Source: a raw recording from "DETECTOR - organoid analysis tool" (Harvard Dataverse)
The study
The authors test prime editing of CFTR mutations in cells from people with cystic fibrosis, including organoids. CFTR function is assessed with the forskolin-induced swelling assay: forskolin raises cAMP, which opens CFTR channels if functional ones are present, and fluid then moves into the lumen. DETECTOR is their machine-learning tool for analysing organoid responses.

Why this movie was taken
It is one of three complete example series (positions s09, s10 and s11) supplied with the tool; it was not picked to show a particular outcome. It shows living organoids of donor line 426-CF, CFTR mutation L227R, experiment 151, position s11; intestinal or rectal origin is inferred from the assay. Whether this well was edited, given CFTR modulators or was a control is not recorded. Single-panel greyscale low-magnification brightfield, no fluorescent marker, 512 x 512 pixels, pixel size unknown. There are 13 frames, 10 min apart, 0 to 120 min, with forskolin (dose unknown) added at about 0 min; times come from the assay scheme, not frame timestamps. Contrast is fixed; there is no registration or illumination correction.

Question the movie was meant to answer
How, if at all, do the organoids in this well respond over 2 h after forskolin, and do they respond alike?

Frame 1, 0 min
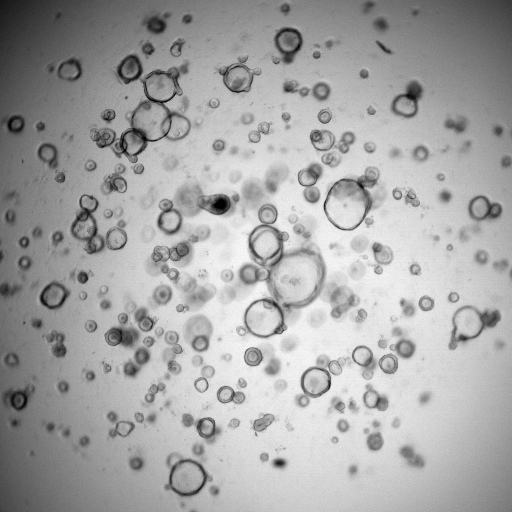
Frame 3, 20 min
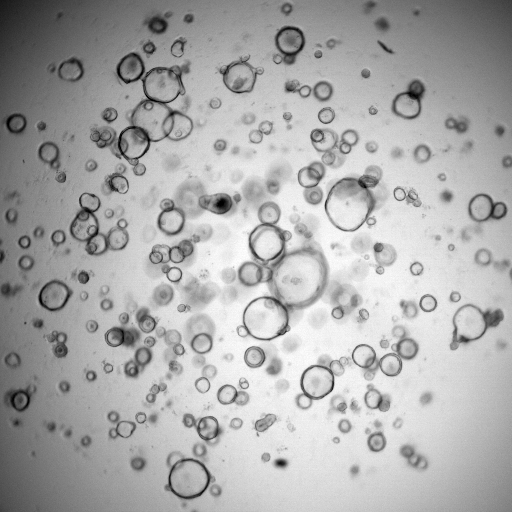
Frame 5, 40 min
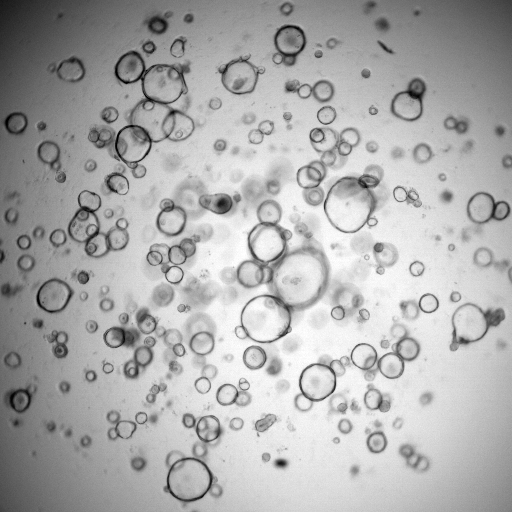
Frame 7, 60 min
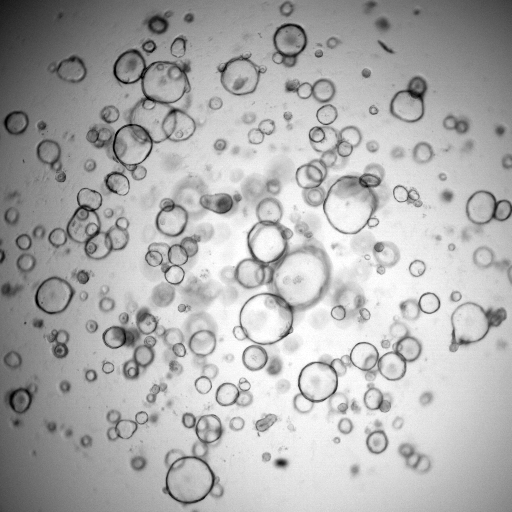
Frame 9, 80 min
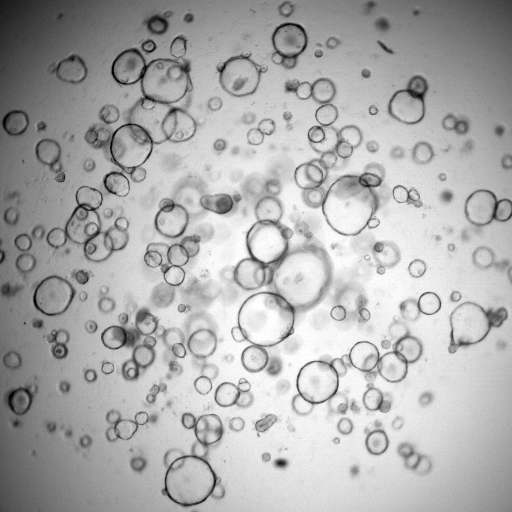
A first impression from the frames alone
Dense organoid loses its black core without inflating, leaving a grey round compartment. The frames show a nearly black core that fades and shrinks over roughly the first 80 min, then holds as a grey round lobe with a crisp edge inside the pear-shaped body. The outline hardly changes. Forskolin organoid assays are usually read by outline area, so this body would score as a non-responder although its interior changes strongly. It is known that bicarbonate and fluid secretion can hydrate and expand packed mucin. One guess is that a small secretory response loosens a luminal plug without enough volume to stretch the wall; another is dispersal or lysis of packed dead cells, or slow tilting of the body. If the change is secretory, it would be a response that size-based analysis misses.

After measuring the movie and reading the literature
Dense organoid's black core clears without swelling
In wells where most miniature guts balloon after a drug that opens CFTR channels, 2 of 20 dark organoids instead kept their size while their dark centres faded to grey, for a reason the films cannot settle.

The cause of this event cannot be tested with these films: there is no well without forskolin or with a CFTR inhibitor, no baseline, no z-stack and no stain, and the well's treatment is unrecorded. What can be tested is whether the event happened, and it did.

Most organoids here respond to forskolin; five measured cysts grow 2.4-3.6 fold in area. A dense pear-shaped body among them loses its near-black centre. Core optical density falls from about 2.3 to 0.38 by 80 min and then levels. The lobe's total darkness falls to 0.38 of its start on a log scale, to 0.60 if dark pixels are capped, and to 0.70 as linear blocked light. The early frames are clipped, so the direction is firm and the size is not. The body stays 22 px high, while its long axis goes from about 44 to 41 px. The grey round compartment is the pear's wide end, seen once the core fades.

Lamp and focus do not explain it. Fixed debris keeps its darkness within 10% and a dense clump in s09 stays unchanged. The darkness does not spread outward; every ring lightens.

Among 20 dark organoids in three movies, 2 clear without growing: this one and a dense body in s09. Fourteen grow with a visible lumen, 2 neither grow nor clear clearly, and 2 are unclear (by eye). So clearing while filling with fluid is ordinary here; clearing without growth is rare.

Dense contents of a lumen are plausibly shed dead cells and mucus, and loosening by secreted fluid fits the early onset and the responsive neighbours. Several measurements go against it. The pear stops changing while cysts still grow. Both clearing bodies shrink slightly. Granular clumps inside plainly swelling organoids persist to the end. Lysis or leakage of dying tissue is a serious rival. So is tilt or altered refraction: a single projected plane of a thick body could produce part of the fading, the s09 body turns as it clears, and the linear loss is only 30%. The secretory reading is neither supported nor refuted.

That interior brightness can carry CFTR information beyond outline size is known: ROMA scores an intensity ratio reflecting a lumen, and lumen area is measured separately. Dark lumens whose dead-cell contents degrade are described in pancreatic cancer organoids. What I did not find in print is the hour-long fading after forskolin without growth. The source paper could not be opened, and the search covered open papers only.

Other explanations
1. Dead or dying tissue losing scatter by lysis, dispersal or leakage, independent of CFTR (about 30%). For: no swelling, slight shrinkage in both bodies (s09 by 11%). Against: the pear's outline stays sharp and no debris cloud is seen; early onset is weak evidence because there is no baseline.
2. Tilt, or changed refraction through a thick body in projection (about 25%). For: long axis shortens 44 to 41 px, the s09 body turns in plane, near-black may be refraction, and the loss is only 30% on a linear scale. Against: constant height, every ring lighter, summed darkness falls on all scales tried. A z-stack is needed.
3. Global focus, lamp or contrast drift (under 3%). Fixed debris is stable and the s09 dense clump x73 y179 stays at OD 0.42.
4. A dark object beneath moving away (about 2%). The core fades in place and nothing emerges.

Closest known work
Nearest: PMC12286166 (opened) and PMC9856584 (opened), which describe rectal organoid morphology analysis (ROMA; Cuyx et al. Thorax 2021, original not opened). Same: an image intensity ratio reflecting presence or absence of a lumen is a CFTR-linked readout separate from swelling. Differs: steady-state classification. What is left as new is only the time course: a black core fading over about an hour after forskolin without outline growth, in 2 bodies.
PMC11269295 (opened), mouse pancreatic cancer organoids. Same: 'dark' lumens filled with dying cells or debris versus clear fluid lumens; contents are shuttled by fluid and degrade. Differs: species, tissue, days, no forskolin in the passages read.
PMC10937908 (opened), OrgaSegment. Same: brightfield lumen area measured inside the outline. Differs: lumen size, not opacity.
PMC10572896 (opened). Same: steady-state lumen area beside swelling. Differs: no clearing of dense contents in the passages read.
PMC12777511 (opened). Same: CF rectal organoids, forskolin, mucin packing. Differs: intracellular mucin in fixed cells.

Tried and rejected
- My first report named s11 x156 y24 and s11 x18 y398 as dense bodies that do not clear. Crops show a ring and a growing walled organoid; both are withdrawn as controls. Only the s09 clump x73 y175 serves.
- My first report called the OD loss a lower bound. Because the export's black level is unknown and the result depends on the floor used, that is withdrawn.
- Threshold segmentation of area mixed core and blur, giving 696 to about 600 px; replaced by ray outlines.
- Ray outline of the s09 oval was unreliable (4-18 failed rays) and its area is not used.
- First outline script failed on import.
- Survey windows of 17 px do not follow growing bodies, so growth and clearing were judged by eye in crops, unblinded and by one observer.
- Outward redistribution of dark material: rejected.
- Search for the original ROMA paper refused, allowance used up.

